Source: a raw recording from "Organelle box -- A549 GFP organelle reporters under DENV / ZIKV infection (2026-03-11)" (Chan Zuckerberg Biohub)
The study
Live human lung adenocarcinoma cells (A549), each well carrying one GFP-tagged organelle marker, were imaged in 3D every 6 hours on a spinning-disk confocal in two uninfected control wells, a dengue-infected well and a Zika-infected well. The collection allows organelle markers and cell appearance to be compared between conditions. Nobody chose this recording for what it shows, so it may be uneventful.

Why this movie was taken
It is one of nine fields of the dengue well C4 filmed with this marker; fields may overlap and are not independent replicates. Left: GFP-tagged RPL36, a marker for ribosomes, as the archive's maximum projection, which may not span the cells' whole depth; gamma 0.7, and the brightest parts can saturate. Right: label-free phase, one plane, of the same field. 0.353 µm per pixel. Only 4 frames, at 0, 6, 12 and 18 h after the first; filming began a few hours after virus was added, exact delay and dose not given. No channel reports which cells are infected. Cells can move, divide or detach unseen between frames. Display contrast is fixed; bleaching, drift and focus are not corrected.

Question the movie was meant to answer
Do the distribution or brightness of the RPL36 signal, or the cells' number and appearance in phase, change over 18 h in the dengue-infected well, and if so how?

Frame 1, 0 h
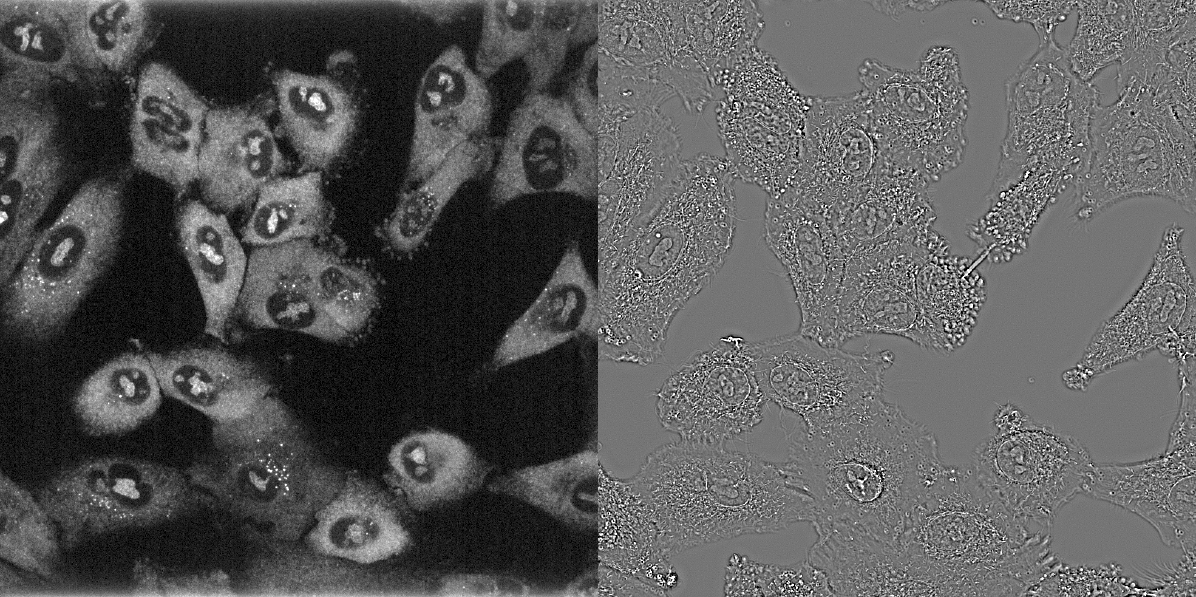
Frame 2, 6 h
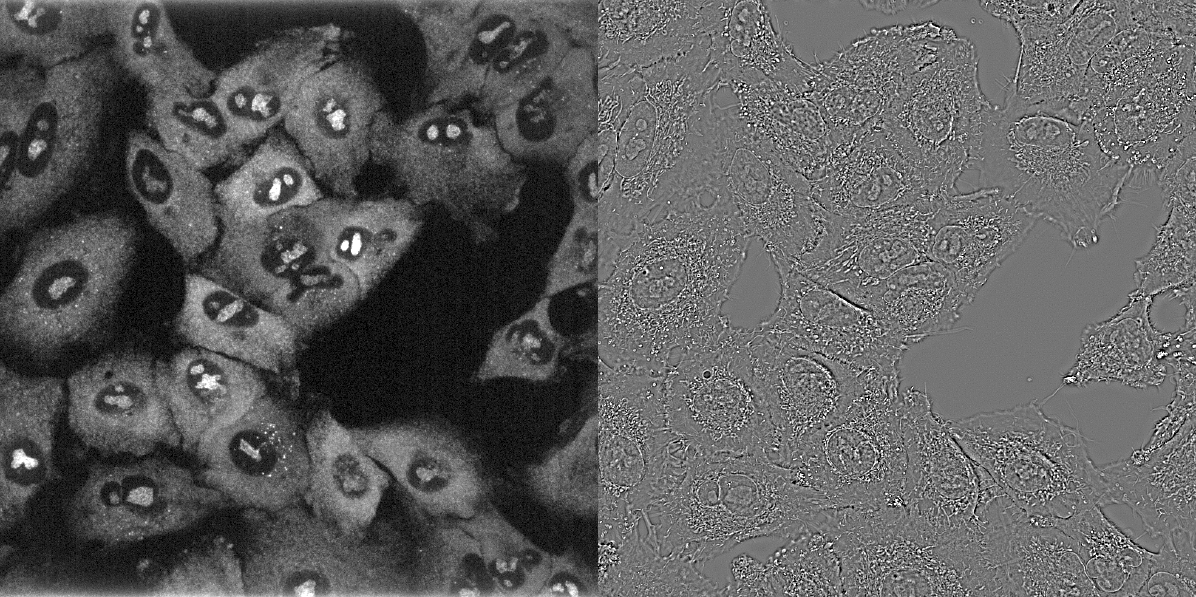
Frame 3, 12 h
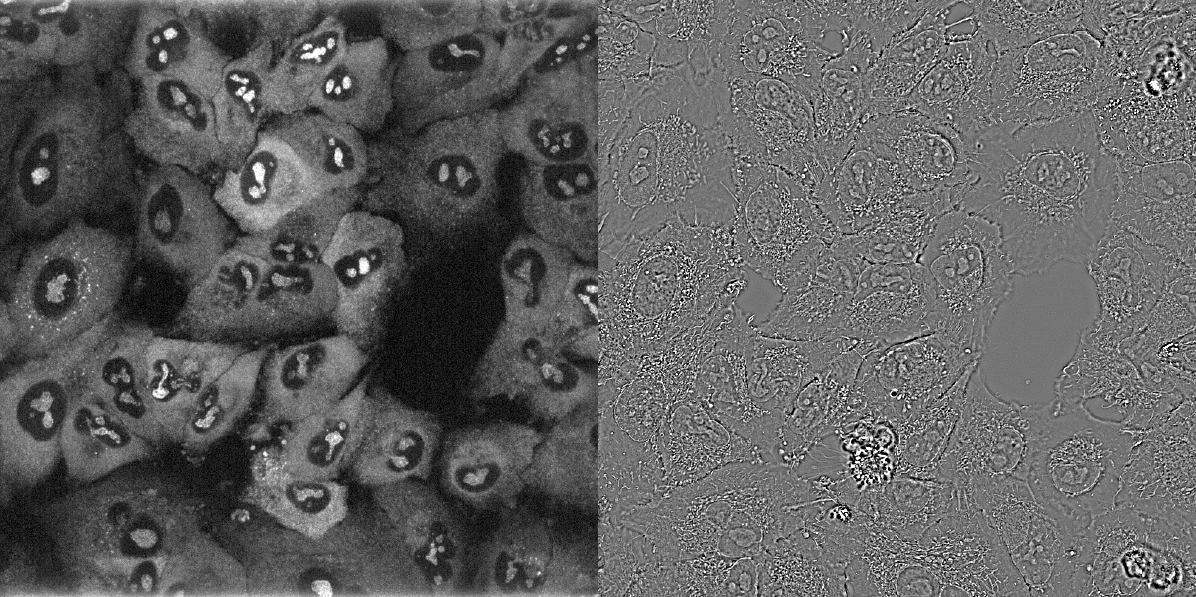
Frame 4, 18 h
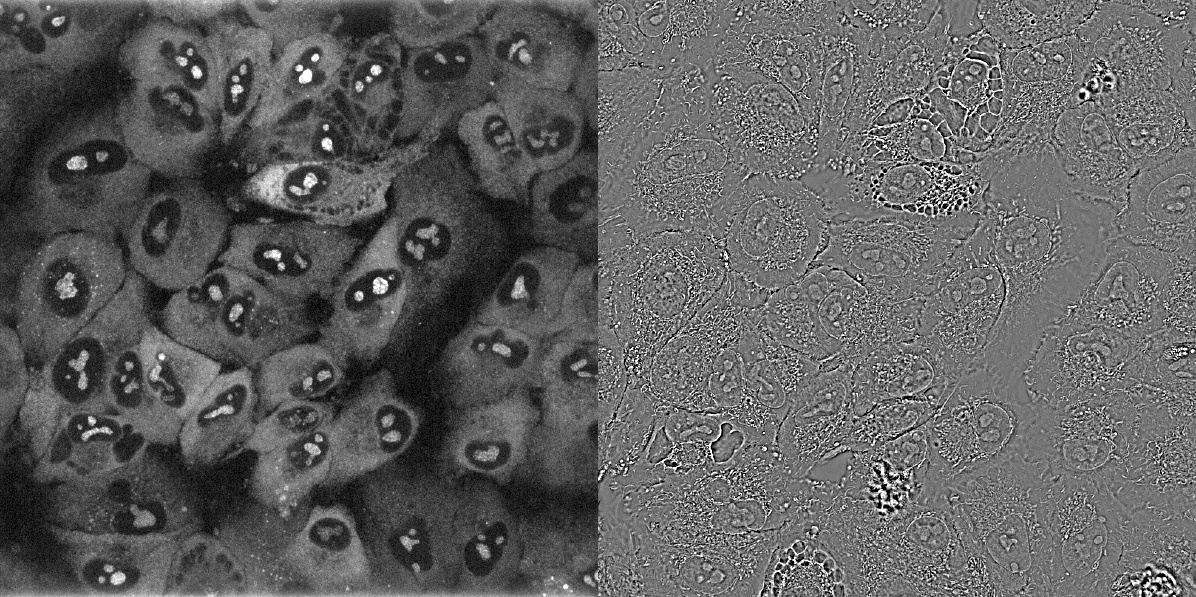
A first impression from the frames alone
Small vacuoles line one cell's periphery, possibly an early stage that begins at the plasma membrane. Seen: at 18 h this cell has many small RPL36-free holes along its edges, while the cytoplasm near the nucleus is more continuous. Cells just above have large, packed vacuoles. Inference: if these are stages of one process, small peripheral compartments may fuse into large ones, which fits endocytic or macropinocytic origin better than swelling that starts in perinuclear ER. Peripheral ER dilation remains possible, and the two patterns could be different processes.

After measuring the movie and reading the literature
Small vacuoles do not line the cell edge
One cell in the dengue well filled with small bubbles between 12 and 18 hours; the ribosome image makes them look lined up along the cell's edge, but the label-free image shows them through the inner cell, including beside the nucleus, so a start at the cell surface is not supported.

The tests that would settle the first reader's idea cannot be run here: no dextran, endosome, ER or infection marker, and frames 6 h apart. What can be tested is whether the vacuoles line the cell's edge. They do not, in the one cell concerned.

The vacuoles are real. At 18 h the cell holds dozens of small compartments that lack RPL36 and appear in phase as dark bodies with bright rims. The same patch shows none at 0, 6 or 12 h. The bodies beside the nucleus are not ordinary granules: the same detector covers 20 % of the zone within 5 µm of this nucleus and about 3 % in 4 of 4 non-vacuolated views.

In the ribosome channel the holes seem to follow the edges. In phase they run along the left and lower nucleus and fill the region to its right. Their share of cytoplasm falls from 0.21 beside the nucleus to 0.02 beyond 15 µm, and is lowest, 0.04, in the outermost 1.5 µm. I first read this as a preference for the nucleus. That is not robust: p<0.05 in 3 of 12 settings, and p=0.18 for the larger bodies, which split 10 to 10 between nearer nucleus and nearer edge. The kept claim is narrower: no enrichment at the edge, and many vacuoles by the nucleus.

The maximum projection could have produced the edge-lined look. Of 41 phase bodies, 18 leave little GFP hole, more so when deep in the cell or small. Cytoplasm above or below would fill such holes. That cause is inferred; the raw stack was not available. The projection and phase plane may also sample different depths.

No sequence is shown. Neighbours with large packed vacuoles were also clear at 12 h, so both types arose in the same interval. By eye, 0 of 8 vacuolated cells in dengue and Zika fields are purely edge-lined, and 7 of 8 have a vacuole next to the nucleus. Vacuolated cells appear in 2 of 2 other dengue fields (same well), 1 of 1 Zika field and 0 of 2 uninfected fields, but the controls are sparser, so infection as cause is untested.

Position does not reveal membrane origin, because macropinosomes move inward. ER-derived vacuolation is described for Zika (review), perinuclear ER expansion for dengue, and macropinocytic vacuoles for drug-treated A549. I file this as a probable new case of a known kind, with low interest.

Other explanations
1) Endocytic, macropinocytic or endolysosomal vacuoles (about 40 %). For: sharp-rimmed watery-looking lumens; A549 can form dye-filled macropinocytic vacuoles under a drug (PMC9267113). Against: no edge enrichment, which is weak because macropinosomes move inward and late endosomes lie near the nucleus (established knowledge). Test needed: dextran, Rab and ER markers; cannot be run here.
2) Early stage of the large packed vacuoles above (about 40 %; compatible with either origin). For: adjacent cells, same 6 h interval, similar look. Against: both types absent at 12 h and present at 18 h, so no order or fusion was filmed. Test needed: minute-interval imaging; cannot be run.
3) Lipid droplets (<5 %): the small bodies share the dark phase polarity of the large vacuoles; inference.
4) General stress or dying cells rather than infection (about 20-25 %). For: no infection marker, debris nearby. Against: 0 of 2 control fields, but those are sparser.
5) Ordinary granule texture mistaken for vacuoles near the nucleus (<5 %): tested, 20 % against about 3 % in 4 of 4 control views.
6) Vacuoles invented by the imaging (<2 %): two channels agree.

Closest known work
Nearest opened: PMC6971992, a review stating that Zika infection gives extensive ER-derived cytoplasmic vacuoles and paraptosis-like death, citing Monel et al. 2017. Same: large vacuoles in flavivirus-infected cells. Differs: Zika, other cells, origin reported.
PMC5470047 (Monel et al.): tried, not in the open collection, figures not checked. PMC9555206 (opened) says it used HeLa, fibroblasts and astrocytes, and itself reports vacuoles in Zika-infected neural progenitors.
PMC7508361 (opened): paraptosis-like vacuolation in Zika-infected human myoblasts.
PMC9640912 (opened): live dengue imaging, perinuclear ER signal rises over 20 h; no match for 'vacuol'.
PMC8121593 (abstract; opened, a check, searched words absent): vacuolated monocytic phagocytes after dengue exposure.
PMC9267113 (opened): drug-induced macropinocytic vacuoles in A549, no virus.
What is left as new: only the setting, live A549 in a dengue well with onset within a 6 h window, and infection of the cell is not shown.

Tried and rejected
An automatic vacuole counter on six movies found 0-3 objects per frame and missed obvious vacuolated cells; it failed its positive control and is not used. A GFP hole detector merged noise and gaps (32 % of its pixels phase-dark) and is not used. The claim that vacuoles prefer the nucleus (p=0.0045 at one setting) was withdrawn after a 12-setting check. Rim exclusion and a null restricted to sites where a body fits changed little.

